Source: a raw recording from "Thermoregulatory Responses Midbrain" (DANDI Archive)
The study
Larval zebrafish, presumably head-fixed, are warmed by a laser whose power follows a random wave, while two-photon microscopy records neuronal calcium plane by plane and the tail is tracked.

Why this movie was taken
One recording of many, collected to sample temperature-related activity across midbrain planes and fish; not chosen for its content and may be uneventful. Fish 3, 6 days old, mitfa-/-; elavl3-H2B:GCaMP6s; vglut2a-mCherry (mCherry not shown). Plane 11 of 30, labelled dorsal midbrain; may include adjoining cerebellum and hindbrain. Left: nuclear GCaMP6s fluorescence; each dot is a neuron's nucleus, brighter as calcium rises. Right: rise above each pixel's 30th percentile, scaled by photon noise; speckle is noise, and movement or focus drift can show. 0-490.3 s, 168 frames, about 2.9 s each (7 raw frames averaged), so brief events blur. 1.04 µm per pixel. Rigid drift correction up to 2 µm; bleaching uncorrected; orientation may be rotated or mirrored. First seconds may reflect scan onset. Temperature: 22.3 °C at 0 s, about 27 by 45 s, 29.5 at 180 s, 25.3 at 250 s, 29.1 at 300 s, then about 27-29. Tail movement is intermittent, e.g. 30-60, 260-300, 330-360, 390-410, 430-450 and 480-490 s.

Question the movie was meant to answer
Does nuclear calcium in this plane change as temperature fluctuates or the tail moves, and if so where and when?

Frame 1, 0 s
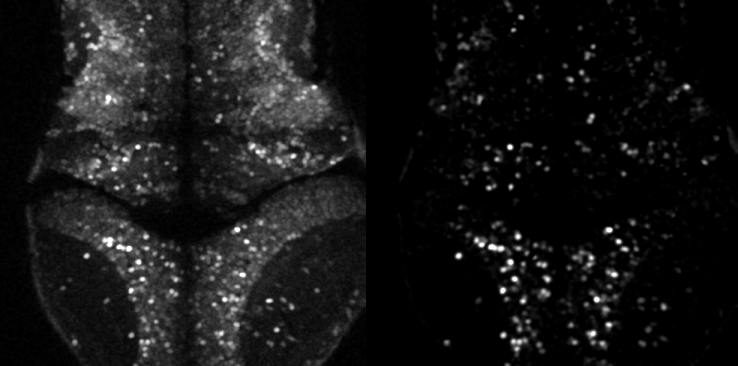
The system is a living larval zebrafish brain in which neurons carry a calcium sensor in their nuclei, so firing raises calcium and brightens GCaMP6s over seconds, outlasting the spikes themselves. Judging from the anatomy, both lobes of the optic tectum are in view: periventricular neurons pack the medial and caudal rim, while the darker lateral neuropil, where dendrites and retinal axons meet, holds only scattered nuclei. Across the V-shaped gap lies what is probably the cerebellum, with dense granule-cell-like fields flanking it and dorsal hindbrain beyond.

In other larval zebrafish work, heat signals from sensory ganglia reach hindbrain circuits that adjust swimming; the tectum mainly processes vision, and the cerebellum combines sensory and motor signals. The fluctuating laser tests whether neurons here follow temperature, its rate of change, or the tail movements that heat can provoke.

At 22.3 °C, before most of the warming, many tectal periventricular neurons on both sides already sit well above their baseline, with fewer and weaker cells in the cerebellum and hindbrain. This could be spontaneous firing or a visual response to the scan starting; uncorrected bleaching may also exaggerate early signal. One frame cannot tie it to temperature.

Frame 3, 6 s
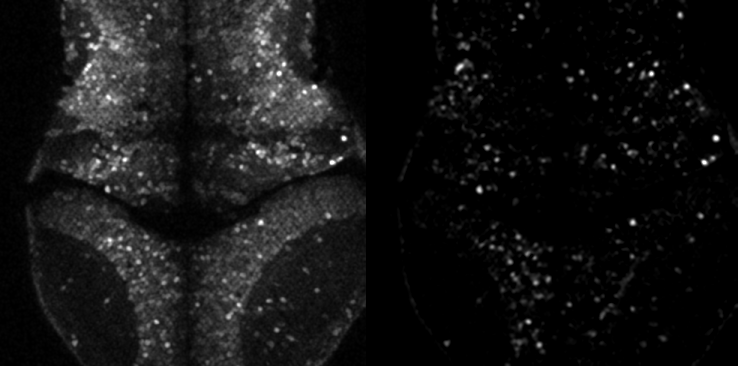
The tectum is coming down from a shared burst of activity. Periventricular neurons that were bright on both sides at 0 s have dimmed by 3 s and mostly lie near baseline by 6 s, with somewhat more residual signal in one lobe. Nuclear GCaMP6s clears over seconds, so most of these cells probably fired around or just before recording began and then stopped, as a brief visual response to scan onset would predict. Bleaching alone fits poorly, because the active nuclei fade far more than their dim neighbours.

The fall is not brain-wide. One tectal neuron near the caudal rim rises, as do a few neurons at the lateral cerebellar edge and scattered hindbrain cells on both sides, including a small lateral cluster on one side. Early warming could recruit some of these, but they rise individually, so spontaneous firing is equally possible. No tail bout is listed here. The faint line along one tectal neuropil border is more likely slight tissue shift than firing.

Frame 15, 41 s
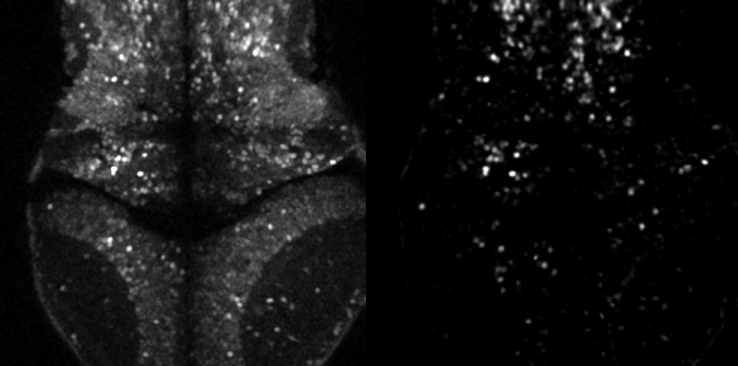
The hindbrain switches from sparse activity to a sudden, two-sided burst. From 18 to 35 s only scattered neurons are active, including a small medial hindbrain group on one side and one cerebellar neuron that stays bright to 41 s. A clump at the tectal neuropil border rises by 18-23 s, then fades, while the rest of the tectum stays quiet.

Between 35 and 41 s, many medial hindbrain neurons far from the tectum brighten together, along with a cluster mainly on one side of the cerebellum. This falls within the 30-60 s tail-movement period, so motor commands or movement feedback probably drive it. Steady warming alone would more naturally recruit cells gradually, although heat may have provoked the movement. However, hindbrain texture changes too, with new dark gaps and fewer lateral bright nuclei, so a focus shift during movement could have brought different nuclei into view; whether these cells decay slowly will help decide.

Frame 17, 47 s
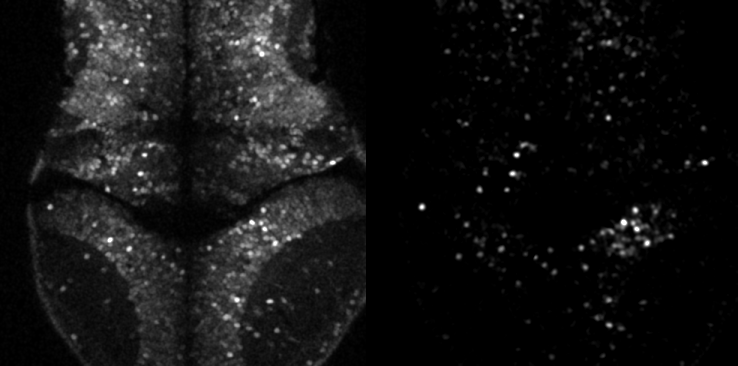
A compact group of periventricular neurons in one tectal lobe fires together. The patch, near the caudal rim facing the cerebellum, is nearly silent at 41 s, bright by 44 s and still active at 47 s, with some members dimming and others staying bright. The opposite lobe shows only weak, scattered activity. Such a local onset fits a tectal assembly: in other larval zebrafish work, neighbouring tectal neurons fire together spontaneously or when one part of visual space is stimulated. Gradual warming explains this abrupt, one-sided event poorly; it falls within the movement period, but one occurrence cannot establish a motor link.

The medial hindbrain signal fades through 44 s and is mostly gone by 47 s. Its stepwise fall fits calcium clearing, but the dark gaps fill in and lateral nuclei return too, so refocusing probably contributed to the earlier burst. Most of the cerebellar cluster also fades, while two medial neurons stay bright, suggesting longer-lasting activity there.

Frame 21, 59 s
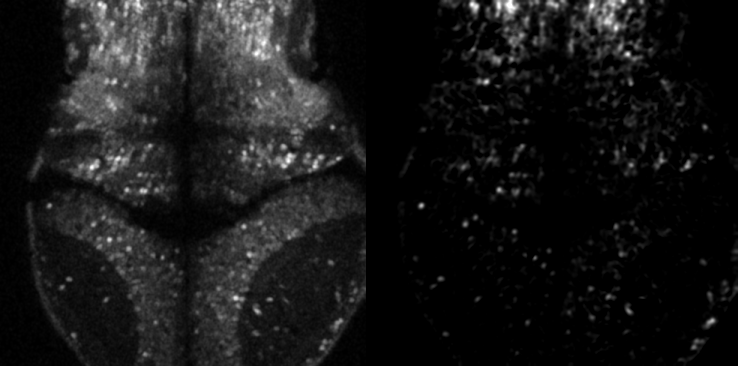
The tectal assembly falls silent one cell at a time. Most of its neurons dim by 50 s, while two neighbours stay bright until 53 s, so they probably fired longer or later than the rest. The opposite lobe does not follow with a matching burst, though one lateral neuron there stays bright throughout. Of the two medial cerebellar neurons, one fades by 53 s, so only the other supports longer-lasting activity. Meanwhile, a few neurons at the lateral cerebellar edge on the assembly's side brighten one after another from 47 to 53 s, a small local recruitment with no clear link to heat.

At 56-59 s the fish probably moves strongly, near the end of the listed tail period: nuclei smear or repeat in rows, about 40% of resting hindbrain nuclei lose their usual contrast by 59 s, and the far hindbrain streaks on both sides. Motor neurons and their inputs may be firing, but displaced tissue alone could give this net-like rise. At 41 s only about one nucleus in ten was lost, so that burst came from nearly the usual plane and is more secure as neural activity.

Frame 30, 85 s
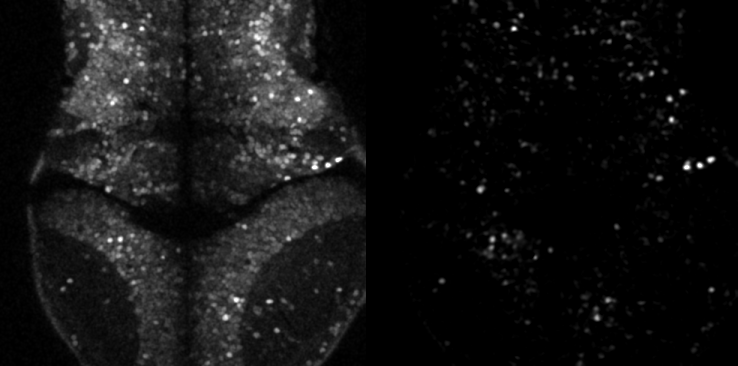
The hindbrain and cerebellum settle after the strong movement, leaving sets of neurons that decay on their own schedules. Hindbrain nuclei already resolve at 62 s, when many on both sides are bright. Their shared rise falls by more than half within 3 s and is mostly gone by 68 s, a smooth fall with the resting nuclei back in place, as nuclear calcium clearing would give. This suggests that neurons really did fire around the 59 s movement. A compact group of medial cerebellar neurons on one side stays bright longer and fades mainly between 73 and 79 s, probably because it fired longer. A small row near the hindbrain midline that brightens at 68 s and fades unevenly could reflect refocusing.

Lateral cerebellar neurons on the opposite side then fire in sequence. One isolated lateral cell stays bright to 70 s and is silent by 76 s, after a neighbour nearer the tectum lights at 73 s; by 85 s that neighbour is one of three strongly active cells in a row. A periventricular patch in the other side's tectal lobe also rises at 85 s. These late, local onsets fall outside the listed tail periods and share no common timing, so spontaneous or sensory-driven activity is likelier than a shared thermal drive.

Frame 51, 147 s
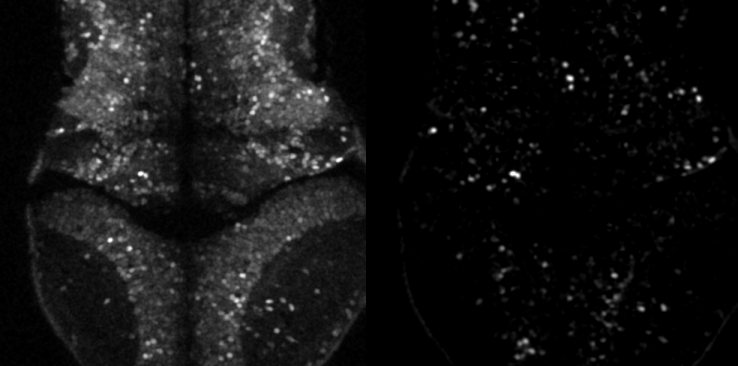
The tectum is producing brief local bursts that move between its lobes. The periventricular patch seen at 85 s is mostly quiet by 94 s, when a larger group fires near the midline of the opposite lobe, on the side of the active cerebellar row. That group fades by 100 s. At 115-117 s a stronger burst fills overlapping territory, with weaker activity across the midline, but its brightest cells mostly differ, so this is not simply one assembly repeating. At 138-144 s the other lobe takes over, with many neurons along its midline and neuropil border active. These look like separate tectal assemblies, spontaneous or visually driven. The 117 s burst coincides with quick rewarming to about 27.9 °C, but the one-lobed bias argues against heat alone.

Medial hindbrain neurons brighten on both sides at 129 s, in a 10 s interval with listed tail movement, and fade over about 12 s. Nearly all resting nuclei stay in place, so firing through motor drive or feedback is likely. The lateral cerebellar row fades by 106 s. On the other side, a medial cerebellar neuron is active at 126 s, dims at 135 s as neighbours nearer the tectum brighten, then returns with an adjacent cell by 147 s.

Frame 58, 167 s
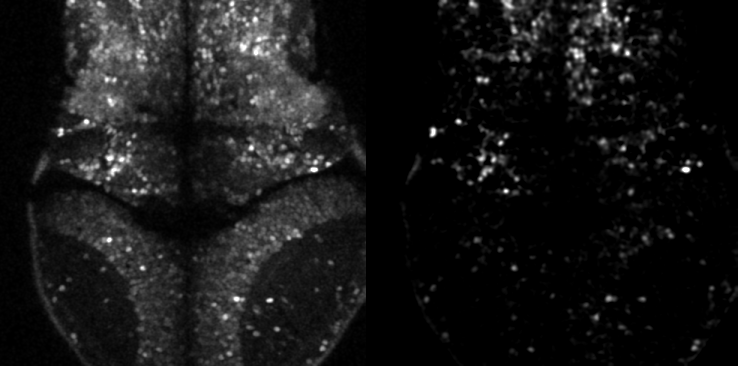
The hindbrain and one side of the cerebellum go through two brief, patterned rises, both in intervals with listed tail movement (7% of 150-160 s and 11% of 160-170 s). Medial hindbrain neurons on both sides begin brightening at 150 s and peak at 153 s with a compact cerebellar cluster, in nearly the same pattern as at 41 s; both have mostly faded by 159 s, about as fast as the fall after 62 s. Most resting nuclei stay in place at 153 s, so a recurring motor-linked network is the likelier cause. In other larval zebrafish work a medial hindbrain stripe is tightly locked to swimming [PMC6134141]. At 164 s nuclei blur, and at 167 s similar hindbrain columns and the cerebellar region reappear while about 30% of resting nuclei are lost, so displaced tissue probably contributes more to this second rise. Warming toward 29.5 °C coincides with both.

The tectum keeps its own timing: neurons near one lobe's midline rise modestly at 159-164 s, between the two hindbrain peaks. A cerebellar neuron beside the tectum, bright at 159-161 s, is another candidate for local firing.

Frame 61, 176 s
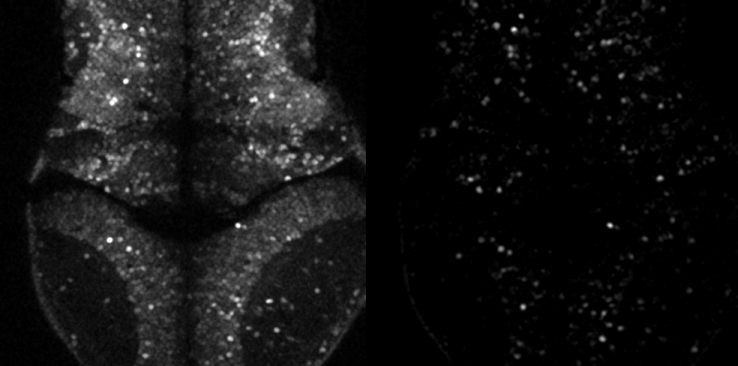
The hindbrain and cerebellum return towards baseline as the fish apparently settles, with no tail period listed here. The patterned rise on both sides of the hindbrain weakens at 170 s and has mostly broken up into separate nuclei by 173-176 s. The medial cerebellar cluster and a bright lateral cell on the opposite side fade over the same period. Calcium clearing could contribute, but the usual hindbrain nuclei return as the pattern disappears, so tissue moving back into focus probably explains much of the fall.

Individual neurons are now easier to trust. One tectal neuron at the caudal rim, near the midline, brightens from 170 to 176 s while most neighbours stay weak, so it is probably firing alone rather than starting another assembly burst. One cerebellar neuron peaks at 173 s and then dims.

The brain quiets as temperature approaches 29.5 °C, so this plane shows no widespread activation by absolute warmth, though a few heat-sensitive cells could still be present.

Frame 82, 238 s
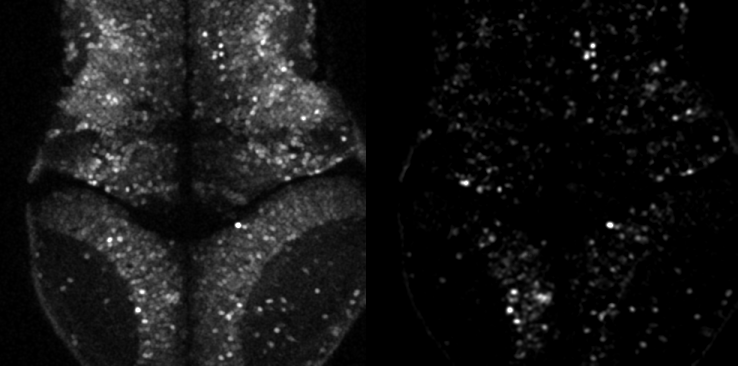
The tectum passes activity between its lobes late in a period when the fish has mostly been cooling. One lobe shows a weak, diffuse rise at 217 s that has largely gone by 229 s, while the other brightens modestly along its caudal rim from 220 to 229 s. From 232 s the first lobe fires again near its midline, and by 238 s several periventricular neurons along its neuropil border, and a denser clump between them and the midline, are strongly active, about twice the level of the other lobe. This uneven, shifting recruitment again fits tectal assemblies better than a response to falling temperature, which should reach both lobes.

The single caudal-rim neuron in the opposite lobe dims after 176 s, recovers from 188 s and is steadily bright from 206 s with a close neighbour, so it was not firing entirely alone.

A pair of lateral cerebellar neurons fires from about 188 to 217 s, and one lasts to 229 s. The hindbrain rises modestly at 188-191 s and 200-203 s with resting nuclei in place, within listed tail movement at 180-210 s, so motor drive or feedback is plausible. A small hindbrain group beside the midline rises at 206-217 s, dips at 229 s and is strong at 235-238 s, when no movement is listed, which suggests intermittent firing rather than simple cold tracking.

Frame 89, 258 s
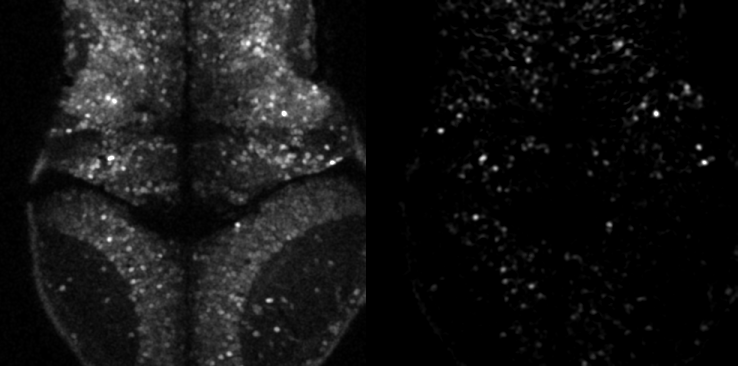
The tectal burst ends, but the same lobe fires again at the lowest temperature. The clump nearer the midline and the neurons along the neuropil border dim at 241 s and are mostly quiet by 244 s, a fall over seconds that fits calcium clearing. At 247-252 s a different group, along that lobe's caudal rim, rises and peaks at 250 s, close to 25.3 °C, with scattered midline activity in both lobes. Cold could have contributed, but similar one-lobed bursts occurred when the water was warm and the rise is confined mainly to one rim, so a tectal assembly fits better. The opposite lobe's caudal-rim neuron stays bright to 250 s, then weakens, so it follows its own schedule.

The hindbrain group beside the midline dims after 238 s and is bright again at 250 s, before the lateral tissue edge reappears at 252 s, which supports intermittent firing rather than refocusing. No tail movement is listed then.

At 252-255 s many lateral cerebellar neurons rise together, most clearly on one side; rewarming or motor preparation could drive them, but so could tissue shift. The hindbrain's net-like texture at 255-258 s probably marks movement near the listed 260 s onset.

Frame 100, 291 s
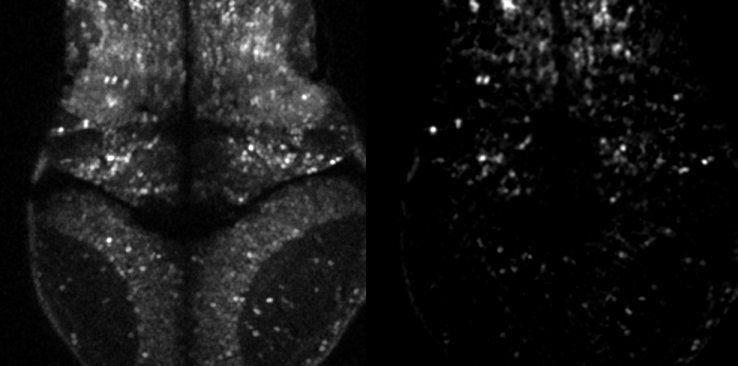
The hindbrain and cerebellum become active through a listed tail-movement period as the brain rewarms, while most of the tectum stays quiet after one early burst. Many lateral neurons on one cerebellar side fade by 270 s, when medial cerebellar neurons, mainly on the opposite side, brighten along with scattered hindbrain cells. At 291 s both sides of the hindbrain brighten in columns, with cerebellar groups on both sides, resembling the 153 and 167 s patterns, which also accompanied tail movement. Motor drive or feedback is the likeliest common cause, but rewarming coincides here.

Focus still confounds this: nuclei elongate into streaks at 276-279 s, and a pair near the cerebellum-hindbrain border is bright then, missing at 285 s and back at 291 s, probably moving in and out of the plane. A small hindbrain group beside the midline stays bright from 279 to 285 s as the surrounding texture changes, making it a better candidate for firing.

At 261 s a compact periventricular patch at one lobe's caudal rim, active at 250 s too, fires again and fades by 270 s. A few tectal neurons flare at 264 s near the midline of the other lobe, and others at 282-285 s near the first lobe's neuropil border; neither matches the hindbrain pattern.

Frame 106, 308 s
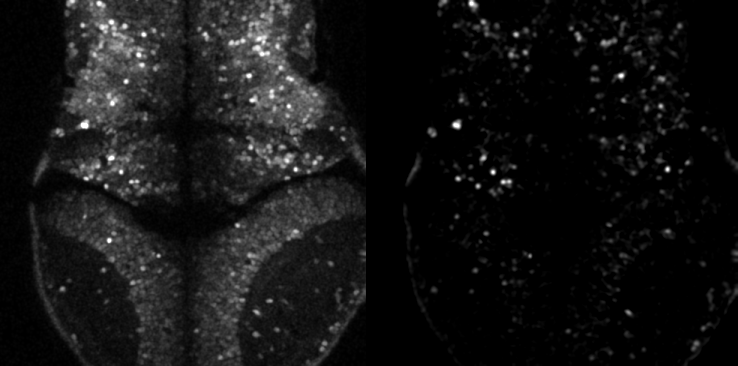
The hindbrain and cerebellum pass from a broad, movement-period pattern to local groups on separate schedules. The hindbrain columns give way to distinct nuclei by 294 s, so refocusing helped make them. A midline-adjacent hindbrain group stays bright to 299 s and then fades within seconds, compatible with calcium clearing. The pair near the cerebellum-hindbrain border disappears by 302 s, but drift could still explain that.

On the same side as the pair, cerebellar neurons nearer the tectum light up between 294 and 299 s, as a bright neighbour farther from it starts to weaken. Several persist to 308 s, past the listed tail period, suggesting sustained firing, perhaps from motor feedback or rewarming. The cerebellar cluster faded near 29.5 °C earlier, so warmth alone explains them poorly. One opposite-side hindbrain neuron also rises at 302 s and stays bright.

The tectum shows no assembly burst near 29.1 °C; the faint network along one lobe's neuropil border from 302 s accompanies brightening tissue edges, so it is probably drift.

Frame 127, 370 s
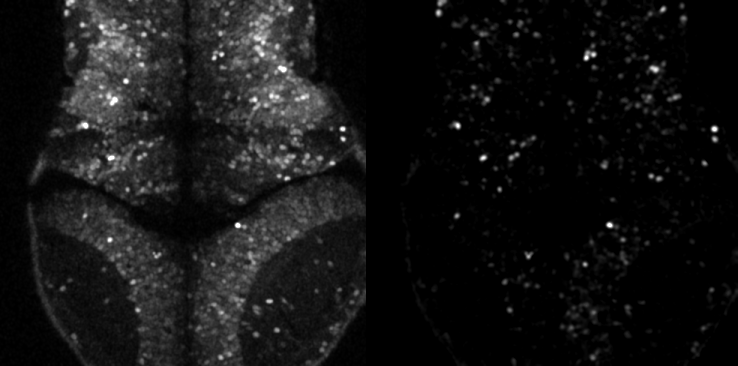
The cerebellum and hindbrain quiet down, then become active again as the tail moves. The cerebellar neurons still bright at 308 s have largely dimmed by 317-329 s, so their sustained firing ended before the main listed movement. At 341 s, inside the 330-360 s tail period, a cluster in much the same cerebellar region brightens with medial hindbrain neurons on both sides, and most resting nuclei keep their place, which strengthens the case for motor drive or feedback. Most of the cerebellar cluster fades by 349 s. At 358 s the hindbrain blurs, but by 361 s its nuclei are sharp and active on both sides, the strongest hindbrain rise of this interval; it decays by 367 s as calcium clearing would, just after the tail period.

The tectum keeps its own rhythm. A patch in one lobe appears at 329 s, spreads toward its caudal rim by 332-335 s, nearly disappears at 341 s and returns weakly at 349-358 s; by 370 s a diffuse group rises in the opposite lobe instead. One caudal-rim neuron there, bright at 317 s, varies and is strong again at 370 s.

After the tail period, a lateral cerebellar pair and a tight medial hindbrain trio brighten separately, which fits local firing better than a shared thermal drive.

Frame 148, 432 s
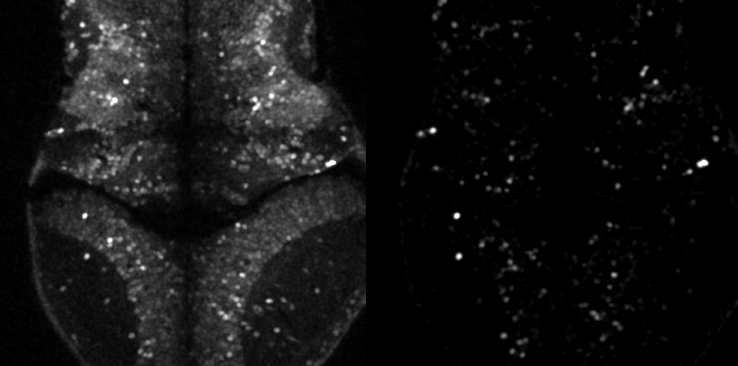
The tectum first completes a two-lobed sequence, and then the hindbrain and medial cerebellum are recruited with tail movement. The diffuse tectal group at 370 s builds into a compact caudal-rim burst at 373-376 s; as it weakens at 379 s the opposite lobe's rim brightens, though tissue shifts in that frame, and both fade by about 385 s. No tail movement is listed then. At 396-402 s, across the 390-410 s tail period, both sides of the hindbrain and a medial cerebellar cluster brighten, again matching listed movement and supporting motor drive or feedback. Some hindbrain displacement accompanies this, but tectal nuclei stay in place. The caudal-rim neuron dips briefly at 399 s and recovers by 405 s, too fast for calcium clearing alone, so slight focus change is likely there. The lateral cerebellar pair had already dimmed by 393 s, before the texture changed, and returns at 414 s, which fits real firing better.

The opposite lobe's rim neuron is bright from 382 s and strong at 432 s, when a second, at the neuropil border, has joined it. One lateral-edge cerebellar neuron is bright from 405 s and gains a neighbour by 432 s, as another small group lights at the opposite edge. These staggered onsets suggest local firing rather than shared heat drive.

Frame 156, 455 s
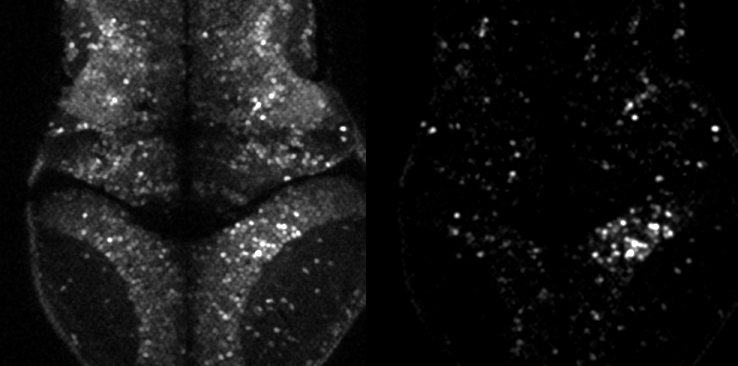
The tectum launches a dense, one-sided burst just after the listed 430-450 s tail period. At 452 s periventricular neurons along the caudal rim of both lobes rise weakly; by 455 s dozens in the lobe opposite the long-active rim neuron are bright, while the other lobe stays weak. This is probably a tectal assembly recruited through local excitation, either spontaneously or by visual input. The surrounding nuclei were already back in place at 452 s, so refocusing is an unlikely cause. Warmth alone would not readily favour one lobe, although an after-effect of movement remains possible.

During the tail period, scattered hindbrain neurons and a cerebellar group on one side brighten at 440-446 s, but lateral cerebellar nuclei vanish and then return by 452 s, so focus again confounds any motor response. The lateral-edge pair fades from 440 s and only weakly returns, so its firing has probably declined. The neuropil-border tectal neuron also goes quiet, while its rim neighbour persists.

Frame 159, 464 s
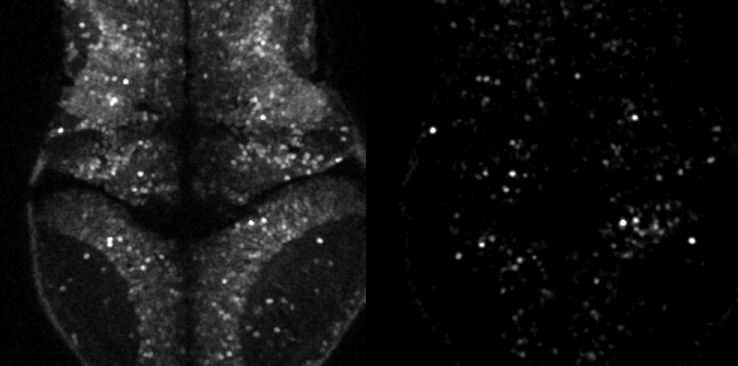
The tectal assembly shuts down within about 6-9 s of its peak. Most of its periventricular neurons have dimmed clearly by 458 s and are weak by 461 s, which suggests that the shared drive was brief and calcium is now clearing. One caudal-rim neuron stays bright to 464 s, when a neighbour joins it, so these two probably kept firing or fired later.

As the burst decays, the opposite lobe shows a diffuse, weaker rise at 458-461 s, and a few neurons at its neuropil border brighten and persist. Its long-active rim neuron fades by 464 s. Activity may have spread between lobes, but the order alone cannot show this.

A cerebellar cluster on the burst's side fades while one member persists; the lateral-edge cell there dims as its opposite-side counterpart stays bright. Tail movement is listed in 460-470 s, but the burst was already fading and the hindbrain shows no shared rise by 464 s, so these separate schedules favour local firing. The resting nuclei are in place at 464 s, so the new neighbour and a sudden neuropil cell are probably real.

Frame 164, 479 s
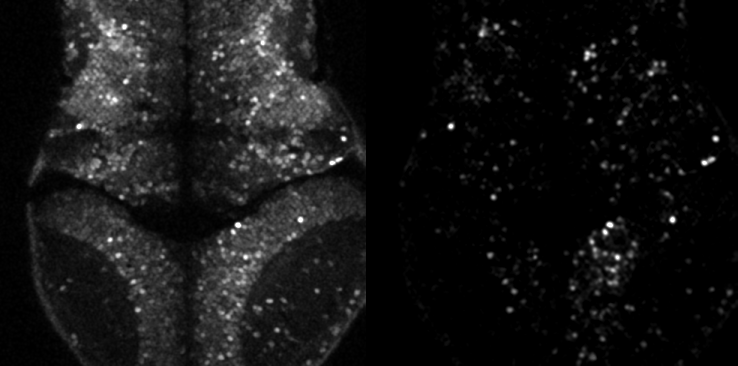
The tectum fires a second assembly burst in the same lobe as at 455 s. By 467 s most of that earlier burst has faded, and the bright caudal-rim neuron dims by 470-473 s as a neighbour nearer the midline lights up and gains a partner by 476 s. At 479 s many periventricular neurons beside this pair brighten within one frame, in a patch closer to the midline than the cells that faded last. A different group in one lobe, with the other lobe quiet, suggests local excitation rather than warmth. Onset just before the listed 480-490 s tail period leaves a visual trigger or link to movement possible.

From 467 s, in an interval with listed tail movement, the hindbrain brightens modestly on both sides, and a tight medial group is bright from 470 to 479 s. On the burst's side, lateral-edge cerebellar neurons strengthen, while the opposite edge cell vanishes at 470 s and a more medial one appears at 476 s. Resting hindbrain and tectal nuclei hold their places through this period, so these exchanges, including the tectal neuron's replacement, probably reflect cells firing in turn rather than a focus shift.

